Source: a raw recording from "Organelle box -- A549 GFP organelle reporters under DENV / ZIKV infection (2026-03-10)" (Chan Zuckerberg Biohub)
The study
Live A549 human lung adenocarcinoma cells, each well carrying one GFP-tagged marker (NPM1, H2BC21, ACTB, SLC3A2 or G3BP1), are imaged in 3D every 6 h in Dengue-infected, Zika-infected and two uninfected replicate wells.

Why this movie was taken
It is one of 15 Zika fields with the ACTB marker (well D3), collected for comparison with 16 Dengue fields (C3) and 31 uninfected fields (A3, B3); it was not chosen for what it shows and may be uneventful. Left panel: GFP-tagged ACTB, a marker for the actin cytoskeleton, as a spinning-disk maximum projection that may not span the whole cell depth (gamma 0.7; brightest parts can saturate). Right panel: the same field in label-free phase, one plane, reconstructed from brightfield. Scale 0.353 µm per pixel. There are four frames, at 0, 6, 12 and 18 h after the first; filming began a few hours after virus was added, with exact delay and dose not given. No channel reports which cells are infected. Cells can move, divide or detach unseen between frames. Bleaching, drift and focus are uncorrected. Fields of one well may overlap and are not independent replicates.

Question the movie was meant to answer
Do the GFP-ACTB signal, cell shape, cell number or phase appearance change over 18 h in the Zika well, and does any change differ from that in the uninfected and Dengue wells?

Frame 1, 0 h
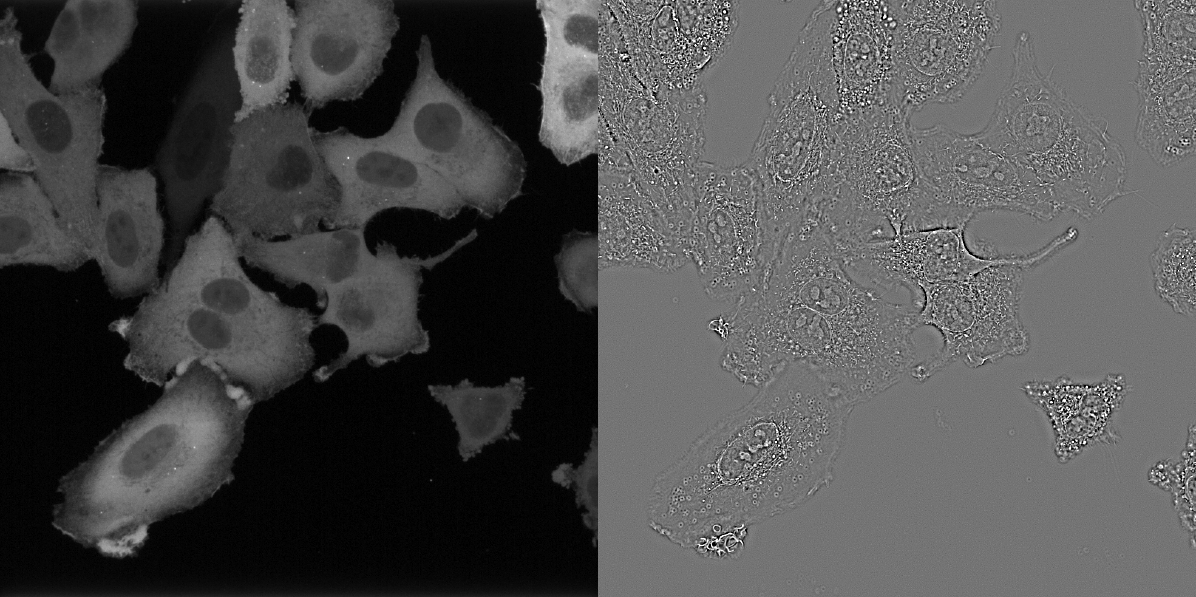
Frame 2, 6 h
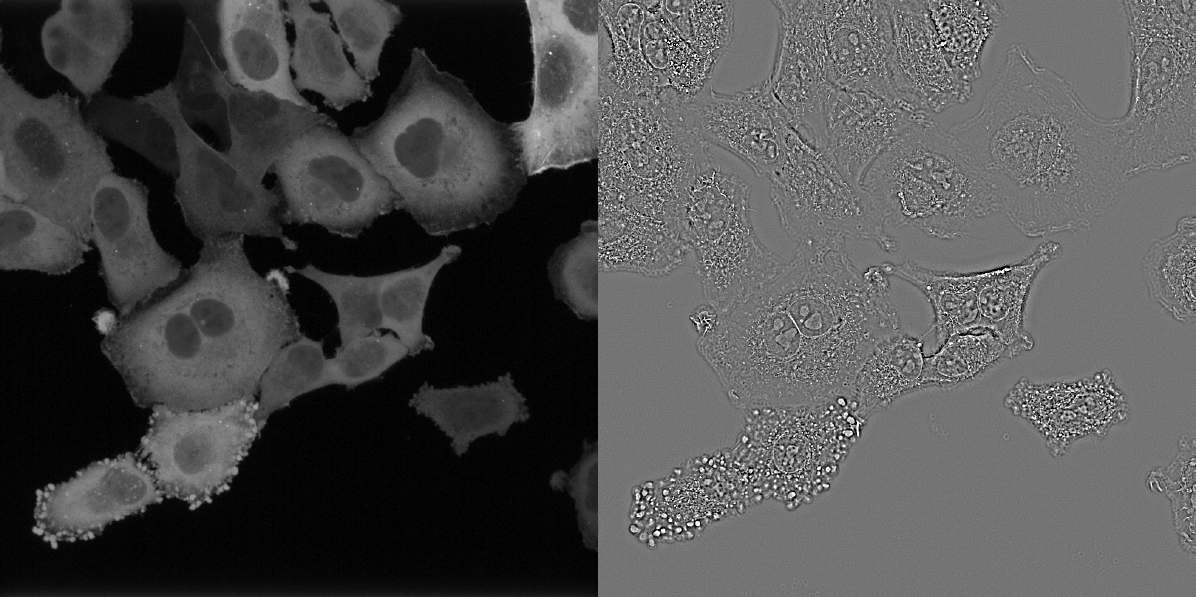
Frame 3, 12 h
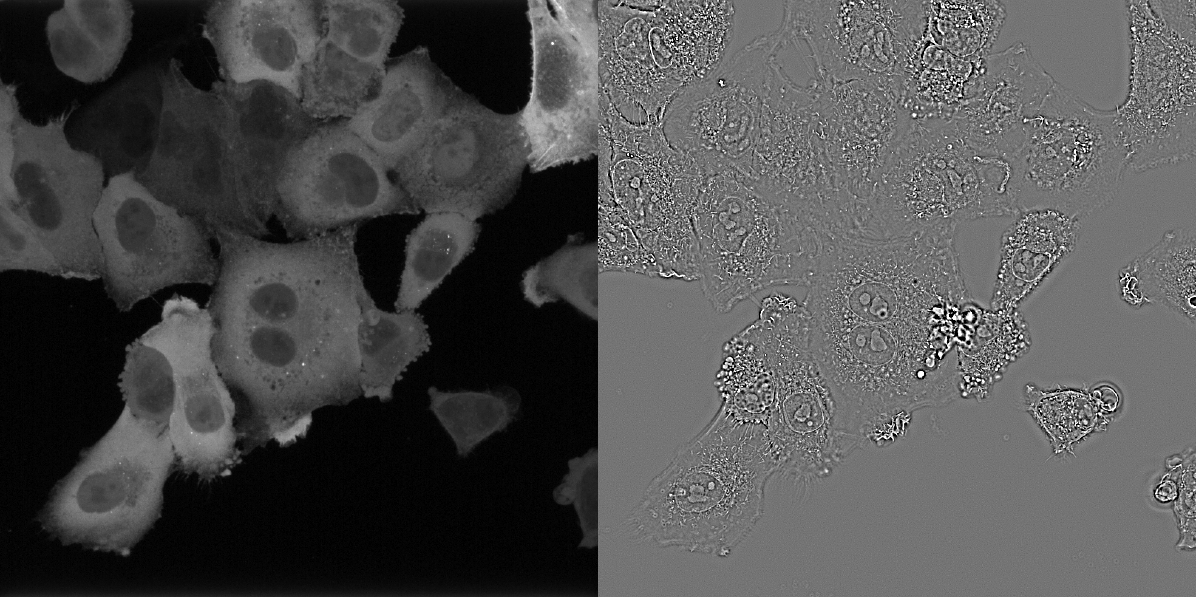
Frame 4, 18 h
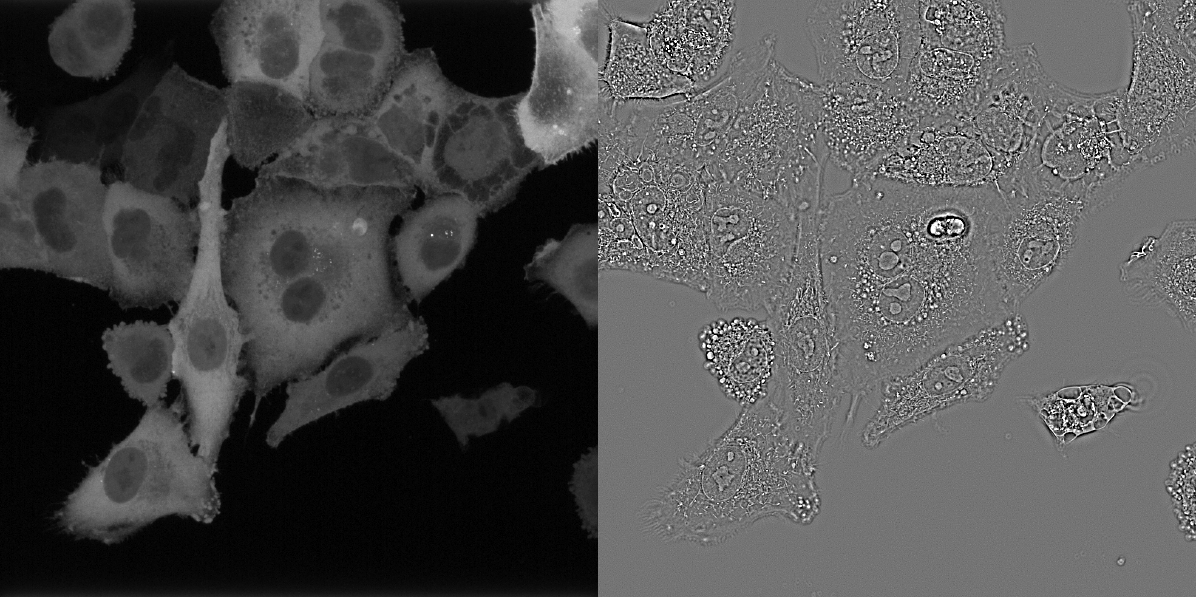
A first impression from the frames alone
Large GFP-free compartments up to about 10 µm, separated by thin actin-containing strands. Seen: rounded GFP-free areas crowd around the nucleus of one cell, smaller ones lie beside the nucleus of its neighbour, and phase shows matching walls. They were not evident at 12 h, so they formed or enlarged within 6 h. Known: Zika causes ER-derived vacuolation in other cells. Inference: ER swelling, swollen endolysosomes, macropinosomes or gaps in retracting cytoplasm could each give this appearance. GFP-ACTB does not identify the membrane.

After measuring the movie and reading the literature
Large vacuoles ring nuclei in Zika-well cells
In all three Zika-well fields opened, about six cells held large actin-poor spaces around the nucleus at 18 hours, which neither uninfected field showed, and which resemble the cell swelling already described for Zika virus.

The decisive tests, infection staining, z-stack enclosure, membrane markers and a second Zika well, are not available here, and my attempt at a blinded count failed because I recognised the fields.

What is seen: about six cells of roughly 60 in three Zika-well fields hold large spaces around the nucleus that are poor in GFP-actin at 18 h, against none of roughly 45 in two uninfected fields. In the main movie one cell has about ten, divided by thin radial walls; its neighbour has two and a few small holes. The larger ones in the first cell measure 4.5-39 µm². They are not evident at 12 h, nor are those followed back in ZIKV_13 and ZIKV_6.

They are not holes down to bare glass. Their minima, 0.039-0.066, exceed those of cell-free gaps, at most 0.025. Single round vacuoles in an uninfected field keep similar residual GFP, so dim but not black is what a vacuole gives in this projection. Yet thin cell margins are equally dim, and the first cell's compartments merge at half depth. Retraction over a thin lamella therefore stays open at about 25%. ZIKV_13, with strong closed walls in phase, is the best evidence for vacuoles; ZIKV_6 is weaker, as its phase and GFP outlines disagree in part.

The projection can hide covered compartments or show unclosed ones, but cannot create the separate phase walls. Bleaching, saturation and global focus loss do not explain them. My automated detector missed the clear ZIKV_13 compartments and gets no weight.

The best explanation is vacuolation associated with Zika, perhaps of the ER; cause and membrane are inferred. Other sources, such as swollen endolysosomes, macropinosomes or a well effect, remain. Zika-induced vacuolation is known: I read passages on myoblasts and neural progenitors, the latter summarising Monel et al., which I could not open. In A549, Zika lowers impedance from about 24 h with rounding.

No paper accompanies the archive. What is left as new is modest: the timing in live A549 cells and a possible contrast with Dengue, where three cells of one field carry many small round vacuoles. Blinded counts over all 62 fields, with z-stacks and markers, would decide it.

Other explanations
1. Cytoplasm retracted onto the nucleus, leaving arms over a thin lamella (about 25%). For: radial spokes, flat phase interior, GFP within the thin-margin range, merging at half depth. Against: closed curved phase walls, strongest in ZIKV_13, and brighter cytoplasm outside the ring. Gaps down to bare glass are disfavoured.
2. Swollen endolysosomes or macropinosomes (about 20%, within the 60% for vacuoles). For: smooth walls. Against: perinuclear packing, no actin-bright rim. Not separable without markers.
3. Vacuolation unrelated to virus, such as stress or a well effect (about 10-15%, cuts across the membrane types). For: single round vacuoles of 4-5 µm² occur in uninfected2_12 at 0 h; only one Zika well. Against: 0 of 2 uninfected fields show clusters.
4. Cell-in-cell (about 5%). ZIKV_13's crescents around round cores and a curved wall in ZIKV_6 (tile 20) resemble it; in B septa join core and rim and no second host nucleus was seen.
5. Lipid droplets (below 3%): the large compartments are irregular, septate and flat in phase.

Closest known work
Nearest opened: PMC7508361 (passages read): ZIKV-infected human myoblasts show paraptosis-like cytoplasmic vacuolation by EM at 48 h. Same: vacuolation after Zika. Differs: muscle cells, fixed EM, infection established.
PMC9555206 (passages read): ZIKV vacuoles in neural progenitors by EM, increasing by 72 h. Its text summarises Monel et al. as massive ER vacuolation leading to paraptosis-like death in HeLa cells, fibroblasts and astrocytes.
PMC5470047 (Monel et al. 2017, EMBO J): closest by title, but could not be opened; known only through citing papers. Whether it used A549 was not checked.
PMC9431523 (passages read): ZIKV in A549; impedance falls from about 24 h with rounding, detachment by about 60 h; no vacuolation in the passages returned.
PMC10766649 (passages read): ZIKV moves F-actin to the perinuclear region; no vacuole passage returned.
PMC10754076 (abstract; opened, no word matched): flaviviruses gather ER in perinuclear replication compartments, not large vacuoles.
PMC7697661 (abstract only): numerous vacuoles in ZIKV-infected neural progenitors.
Left as new: live timing (between 12 and 18 h of filming) in GFP-ACTB A549 cells, and perhaps the different look in Dengue.

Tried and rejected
Generic dark-basin detectors mostly returned nuclei and clefts and did not separate conditions. A stricter detector, with thresholds set after seeing the images, gave at 18 h ZIKV 9, 8, 1; DENV 6; uninfected 1, 1. It missed the obvious ZIKV_13 compartments, failing its own positive control there, and uninfected fields gave up to 5 at other times; I give it no weight. Shuffled tiles did not blind me. Half-depth sizing failed for several compartments because regions merged. Nuclear/cytoplasmic ratios used hand-placed points, some misplaced; dropped.
Processing: the maximum projection can hide compartments covered by cytoplasm, or show spaces that are not closed outside its depth range; it cannot make the separate phase walls. Gamma was reversed before measuring. Image reduction may blur thin septa. Four sparse frames cannot give the exact onset. Bleaching, saturation and global focus loss were rejected.

